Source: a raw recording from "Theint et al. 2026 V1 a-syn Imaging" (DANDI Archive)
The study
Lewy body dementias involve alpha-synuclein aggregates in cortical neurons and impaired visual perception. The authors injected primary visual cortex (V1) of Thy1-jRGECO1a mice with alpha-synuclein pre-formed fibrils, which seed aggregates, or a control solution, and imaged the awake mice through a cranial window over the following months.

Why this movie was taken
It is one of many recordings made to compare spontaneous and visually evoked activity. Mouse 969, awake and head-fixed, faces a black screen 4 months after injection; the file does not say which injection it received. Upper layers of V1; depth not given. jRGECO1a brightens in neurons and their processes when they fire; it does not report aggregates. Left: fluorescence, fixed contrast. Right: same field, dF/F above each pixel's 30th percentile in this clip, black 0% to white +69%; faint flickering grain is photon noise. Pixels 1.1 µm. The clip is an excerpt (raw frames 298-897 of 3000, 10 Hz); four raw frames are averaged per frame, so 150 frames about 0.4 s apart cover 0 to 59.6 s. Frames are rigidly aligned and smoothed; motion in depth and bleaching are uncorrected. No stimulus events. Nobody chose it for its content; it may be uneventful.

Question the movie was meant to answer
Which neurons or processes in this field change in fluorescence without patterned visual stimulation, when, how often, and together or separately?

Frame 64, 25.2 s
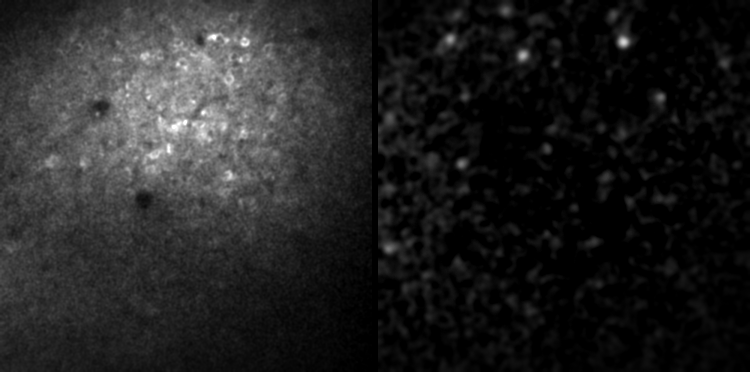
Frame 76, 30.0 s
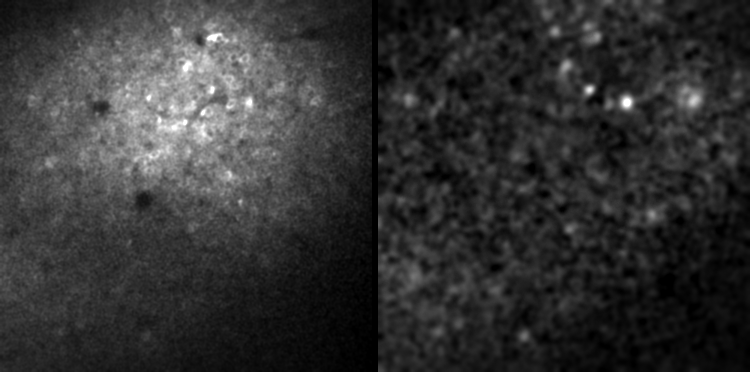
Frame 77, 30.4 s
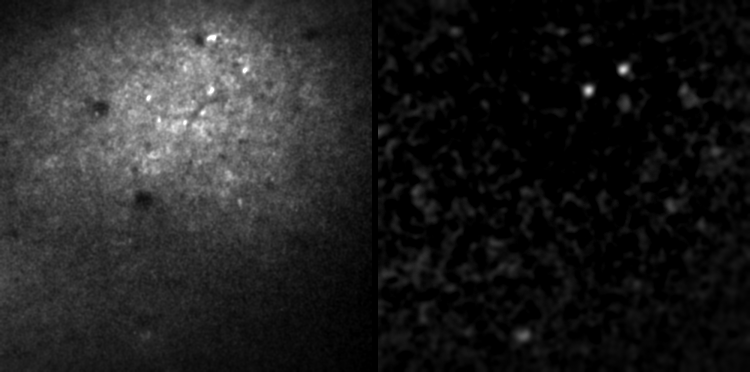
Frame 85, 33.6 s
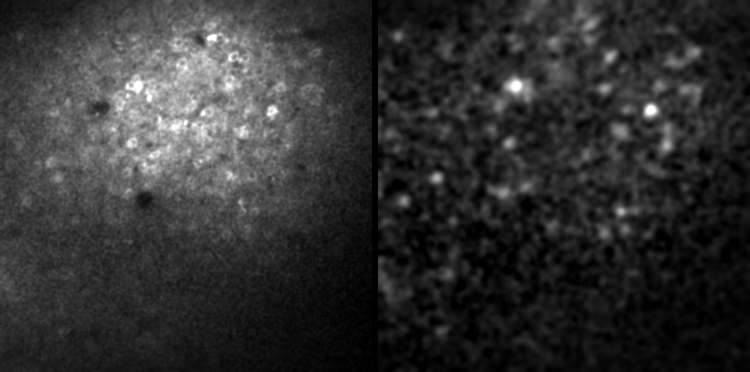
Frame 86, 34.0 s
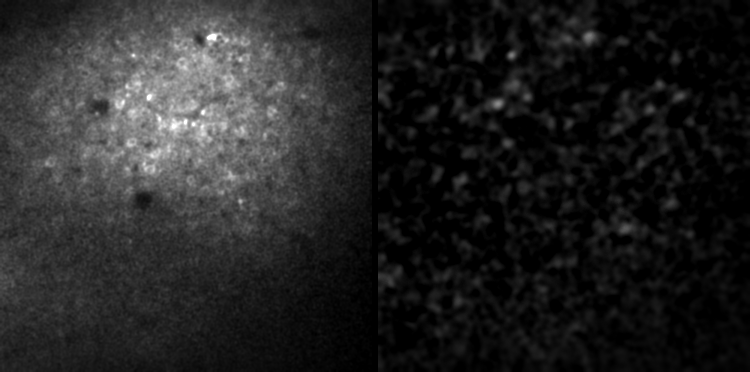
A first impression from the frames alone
The same distant trio rises together three times in about 3 s, then uncouples. The three somata are raised together at 32.0, 33.6 and 34.8 s and fall nearly together between rises. The third member is weaker at 33.6 s. At 36.4 s the right-flank cell rises without the other two. Established: V1 contains recurrently coactive ensembles without patterned input. Inference: a transient shared drive recruited the trio about every 1.2-1.6 s and then lapsed. A slight focal change near 33 s could have altered amplitudes, but would not easily produce three matched rises and falls in separated cells.

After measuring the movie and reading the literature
Three distant brain cells flash together three times
In one one-minute clip of an awake mouse facing a black screen, three visual-cortex cells 63 to 159 micrometres apart brightened together three times in about three seconds, more precisely than chance predicts, which fits the small co-active cell groups already known there.

What could not be tested comes first: there is no behavioural record, no control fluorophore, no treatment label and no access to the full 10 Hz recording. The cause of what follows is therefore inferred.

Three neurons in the upper layers of visual cortex flashed together in 3 of 3 claimed rises. They lie 63, 151 and 159 µm apart. After local neuropil subtraction they rise by 55, 60 and 72% at 32.0 s, by 48, 32 and 72% at 33.6 s, and by 37, 45 and 39% at 34.8 s, with falls between. Their traces align at zero lag (0.86-0.90) far better than one frame away (0.30-0.42).

It is unlikely to be focus or brightness: 183 static bright sites changed by a median below 1% at these frames, and the trio is unrelated to field brightness (r 0.01) or to the other sites' mean (r 0.06). Removing both leaves pair correlations of 0.72-0.77. Averaging to 0.4 s hides finer order but cannot select three distant cells.

Choosing three cells after watching invites chance, so I searched every triple among 150 sites. Only this one shared three peaks within eight frames. None appeared in 400 circular-shift, 360 rate-preserving or 150 jittered surrogates. No equally strict trio appeared in 5 other movies. Looser triples, sharing two peaks, exceeded circular shifts in 5 of 5, but survived the rate-preserving test in only 4 of 5; the grating movie failed it. At a looser threshold this movie holds a second, dimmer trio.

The first reader's ending needs correction. At 36.4 s the right cell does not rise alone: the lower left cell rises by 21%, and only the upper left cell is silent. The trio had risen weakly together at about 15 s, and its pairs stay correlated outside the episode (0.37-0.52). Membership loosens rather than uncouples. Nor is the trio exclusive: at 33.6 s 21 sites are active, the most in this clip, which leaves a broader arousal or movement event possible as the drive.

I infer a small co-active ensemble. Recurrent coupling and common input are not distinguished, two intervals cannot establish a rhythm, and nothing can be said about alpha-synuclein. The trio cannot be followed: the other recordings from this mouse show different fields.

Spontaneous, scattered, stable or transient groups in mouse visual cortex are established (PMC8376248, opened); only this instance is new. The source preprint could not be opened. The observation is real, ordinary in kind and of modest interest.

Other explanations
1. Focus or axial movement (0.03). Against: 183 static bright sites had median change -0.1, 0.7, 0.1% at frames 81, 85, 88; sharpness ordinary, residual shifts at most 0.4 px. For: similarity of inactive pixels to the mean is slightly low at 81 and 85 as listed (0.848-0.866 near these frames; median 0.863, MAD 0.009), the share of static sites above 20% is highest at 85 (5.5%), and there is no second fluorophore, so not fully excluded.
2. Whole-field brightness or neuropil (0.02). For: field brightness peaks at 85. Against: r 0.01 with the trio over the clip; coupling survives its removal.
3. Chance among bursting cells (0.05). Against: 0 of 400, 0 of 360 and 0 of 150 surrogates. For: the offsets show C's own repeated spacing helps matching.
4. A broad arousal, movement or visual event as the source of the shared drive (0.35; compatible with the best explanation). For: 21 co-active sites at frame 85, the maximum of this clip, against a shuffle 95th percentile of 15. Against as a sole account: 10 sites at 81, 6 at 88, with the trio in all three, and r 0.06 with the other sites. Untested without behaviour.
5. Processes of one neuron (about 0.01). Against: separate somata, B and C clearly ring-shaped, 63-159 µm apart. A is more compact and has active neighbours at (128,86) and (149,89), so its amplitude at 85 may be slightly contaminated.
6. Alpha-synuclein effect: cannot be tested; injection unknown.

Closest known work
PMC8376248 (opened, passages), nearest known: spontaneous co-active groups in layer 2/3 visual cortex of awake mice, above circular-shift chance, stable and transient, mapped in space. Same: recurrent co-active groups without patterned stimulus, same kind of null. Differs: GCaMP6, 5-min sessions over weeks, blue screen. Left as new: only the instance, one trio with three aligned rises in 3 s; the passages read do not describe such a train.
PMC8643497 (opened, passages): fibril-seeded mice, somatosensory cortex; pair correlations raised during whisking, not at rest. Same: alpha-synuclein setting and pair synchrony. Differs: area, striatal seeding, group statistics; treatment here unknown.
PMC9197391, PMC11015011, PMC4338011 (not opened, search openings only): V1 ensembles and spontaneous correlations.
PMC6181368, PMC4846379 (not opened, search openings only): mouse line and indicator.

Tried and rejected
Duplicate frames: none. Global brightness and population mean: no relation to the trio. Focus, sharpness, residual shift, landmarks. Static-site brightening. ROI size and neuropil estimate. Field matching to the other two mouse-969 recordings, with flips: no clear match. Confusion of A with neighbour D (149,89), which fires at frame 89: separate body, r -0.11. Searches for repeated assemblies and slow rhythms found nothing closer.
Could projection, averaging or excerpting have produced it? There is no depth projection. Averaging four raw frames limits lags to 0.4 s, so finer sequences could look simultaneous, but it cannot place rises in three distant cells and not elsewhere. Rigid alignment and smoothing do not couple sites 63 µm apart. Excerpting cannot create the coincidence but means its rate over the full 300 s recording is unknown, and the right panel's baseline is clip-specific; traces were taken from the left panel.
Not possible here: all 3000 raw frames, 10 Hz lags, behaviour, treatment, control fluorophore.

